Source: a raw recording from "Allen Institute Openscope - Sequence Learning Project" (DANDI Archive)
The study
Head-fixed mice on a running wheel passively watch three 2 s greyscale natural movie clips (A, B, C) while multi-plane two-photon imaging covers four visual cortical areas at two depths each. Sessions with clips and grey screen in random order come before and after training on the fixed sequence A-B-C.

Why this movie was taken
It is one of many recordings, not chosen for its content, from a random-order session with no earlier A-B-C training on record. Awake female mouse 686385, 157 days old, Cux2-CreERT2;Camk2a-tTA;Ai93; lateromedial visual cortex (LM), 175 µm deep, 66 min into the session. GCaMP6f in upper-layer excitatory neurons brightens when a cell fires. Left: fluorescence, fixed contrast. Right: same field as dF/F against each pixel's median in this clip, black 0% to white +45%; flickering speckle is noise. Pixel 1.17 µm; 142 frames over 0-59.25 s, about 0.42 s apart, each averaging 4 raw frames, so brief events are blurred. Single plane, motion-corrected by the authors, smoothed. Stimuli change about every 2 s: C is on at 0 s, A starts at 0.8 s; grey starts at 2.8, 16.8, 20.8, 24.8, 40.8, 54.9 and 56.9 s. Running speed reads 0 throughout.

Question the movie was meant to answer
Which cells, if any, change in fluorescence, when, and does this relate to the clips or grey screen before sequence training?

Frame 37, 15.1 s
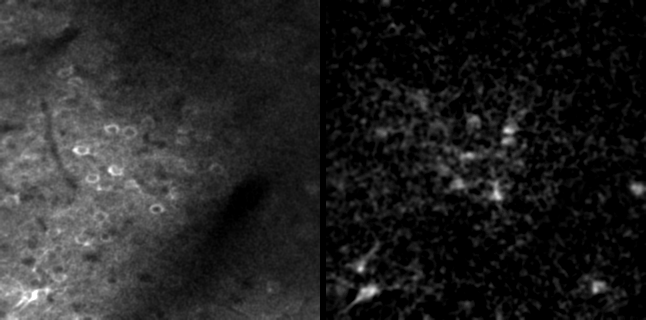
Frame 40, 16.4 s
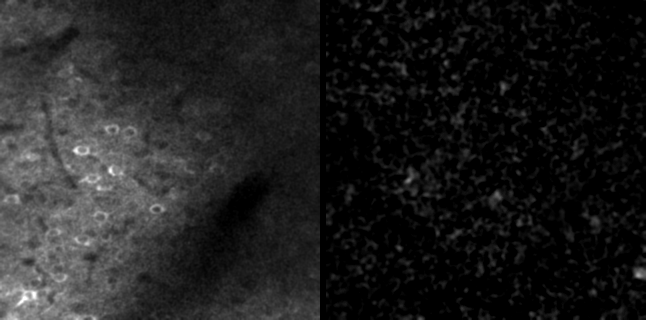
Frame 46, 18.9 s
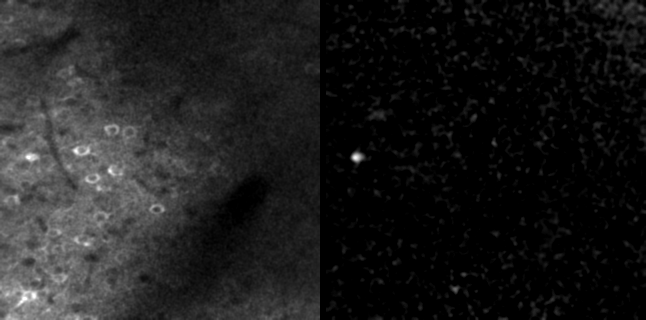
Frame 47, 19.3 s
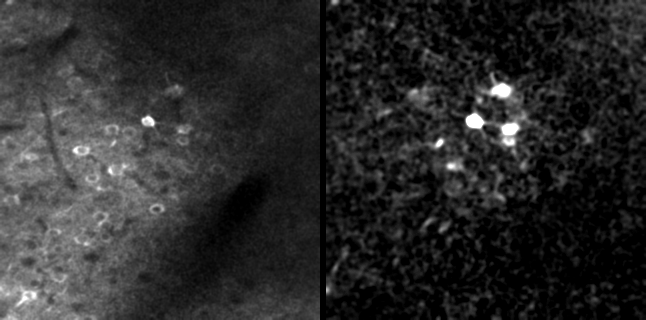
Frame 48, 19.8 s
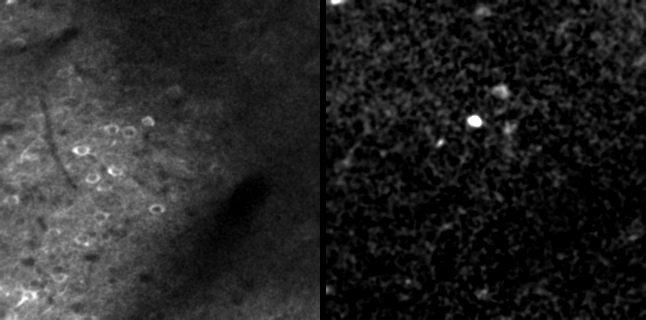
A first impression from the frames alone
Two neurons answer the opening of clip C on every complete showing, before sequence training. Seen: the pair lights together early in C (e.g. 13.4, 23.5, 37.4, 45.4, 51.3 s; the notes give eight of eight complete C clips). The farther soma stays quiet in A, B and grey, and starts to rise again at 59.2 s. The signal is largely gone by 0.8 s into the clip (51.7 s). At 0-0.4 s, when only the end of C was showing, the pair is silent, which fits tuning to C's opening images and not to C as a whole. Established: layer 2/3 firing is usually sparse and variable, so this reliability stands out here. Inference: common visual features drive both cells.

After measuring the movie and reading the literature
Two neurons reliably mark one clip's opening
In one mouse passively watching three short clips, two of 97 visual cortex cell-sized spots brightened soon after the start of the same clip on all eight complete showings in a one-minute recording, and the spots at the matching places kept that preference a week later, though one of them also brightened at a few other screen changes.

Limits first. The tests that would show the cause could not be run: comparison with clip pixels, receptive fields, eye tracking, a clip C started midway, and full-session traces. What follows is timing, from one minute in one mouse.

Two of 97 ROIs in this LM field rose on all eight complete C clips (8/8 each). The far cell is exclusive: its smallest C response (25% dF/F) is three times its largest response to 21 A, B or grey onsets (8%). The near cell is not, with 3/21 other onsets reaching 54-66%. Both rise after the first 0.1 s, peak in frames stamped 0.3-0.7 s and have mostly faded by about 0.8 s, blurred by 0.42 s averaging. Both are silent late in C, at the movie's start. Results hold over ROI size, neuropil factor and thresholds, apart from a 7/8 for the near cell in some strict settings.

Processing cannot easily produce this. It is a single plane, signals are soma-sized, shifts are at most 0.11 px, nothing is saturated or repeated, and frame averaging cannot lock events to one clip in a random order. Label shuffling gives a best reliability of 0.625 at the 95th percentile. The one-minute excerpt does limit it: eight of the session's many C clips.

One movie could test it again: the same field a week later, after two A-B-C sessions. At sites fixed by registration, the far site answered 9/10 C and 0/19 other onsets; the near site 7/10 and 2/19. One far response was only 9%. That these are the same cells is inferred: sites agree within 1.0 and 2.2 px, but only 12 of 97 ROIs found a partner after a simple shift. A fourth C-preferring site largely faded, so persistence is claimed for two sites only.

"Common visual features drive both cells" is partly supported. C drove both cells after A, B, C and grey, which fits drive by the opening image. Amplitudes do not co-vary (rho 0.14 and 0.18), which argues weakly against coupling. The cells also differ: the near cell fired at 4/4 grey onsets after C but 1/12 others (p 0.0027, post hoc; later movie alone 3/3 against 0/6, p 0.012), and not for C-to-A (0/8) or C-to-B (0/4). A local brightness step is one untested explanation, in line with difference-image coding in ferret (PMC2860500).

The nearest known result is V1 movie episodes with stable timing and variable gain (PMC8397750). New here are the area, the random order and the short clips. The record reports no responses, and I found no paper on this dataset. I judge it a clean new case of a known kind.

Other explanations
1) Generic onset or arousal: A and B openings 0/14 far, 1/14 near; running 0; pupil not available. 0.03.
2) Chance pick from 97 ROIs: permutation (0.625 against 1.0) and the week-later test at predicted sites go against it. <0.01.
3) Motion, focus, stimulus light, neuropil or processing: shifts at most 0.11 px, soma-confined, result unchanged over ROI and neuropil settings. Averaging 4 frames blurs time but cannot lock events to C in random order; single plane, no projection. 0.02.
4) Eye or pupil movement evoked by C that then drives the cells: not testable. 0.05.
5) Coupled pair or assembly: uncorrelated amplitudes and near-only events go against it, weakly because n is 8 and 10. 0.05.
6) Expectation of the sequence: not needed, since order is random with no A-B-C training on record. Not tested after training (one B-to-C transition, cut off).
7) Different cells at the same sites a week later: sites within 1.0 and 2.2 px of prediction; a random site has 0.03 ROIs within 4 px. But only 12 of 97 ROIs have a partner within 4 px after one mean shift, depth differs by 10 µm, and detection finds active cells only. Identity is inferred. This would weaken only the week-later part.

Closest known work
- Nearest: PMC8397750 (opened in passages). Mouse V1 cells answer a repeated natural movie in sparse, well-timed episodes (median about 0.66 s) that keep timing but change gain across weeks. Same: brief timed response, kept at matching sites, variable amplitude. Differs: V1, one 30 s continuous clip after grey. Left as new: LM, 2 s clips in random order, so the response is shown after four different preceding stimuli; and the near cell's after-C grey response, which is only a lead.
- PMC8397766 (opened in passages): V1 movie response events, some stable and some drifting. Same: partial stability. Differs: one movie, V1.
- PMC2860500 (opened in passages): ferret areas 17/18, early activity after a change from A to B resembles B-A. Same: would fit the near cell. Differs: anaesthetised, multiunit, synthetic patterns.
- PMC10619982 (not opened; abstract): movie-fields widespread in mouse visual areas.
- PMC10849505 (not opened; abstract): sequence learning in V1 layer 2/3; learned timing.

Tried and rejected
- C amplitude depends on the preceding stimulus: near p 0.066, far p 0.41, third p 0.18. Not claimed.
- Near leads far by under 0.1 s: bins are 0.42 s. Not claimed.
- Uniqueness of reliable cells: not claimed. A PM ROI in rec_16015104 reached 6/6 at 1.2 s into A in an uncorrected 15-way search.
- After-C grey response as a population feature: in the main movie 5 of 97 ROIs meet the criterion (only one C-to-grey event there), in the later movie 1 of 58. Not claimed beyond the near cell.
- Persistence of all C-preferring sites: a third site went from 6/8 to 6/10 but is unselective in the main movie (grey 3/7, A 1/10); a fourth (6/8) largely faded, with 1 clear response (17%) in 10. Persistence is claimed only for the two sites.
- Full-session test: not possible, 1 min per session.
- First script failed on an import.

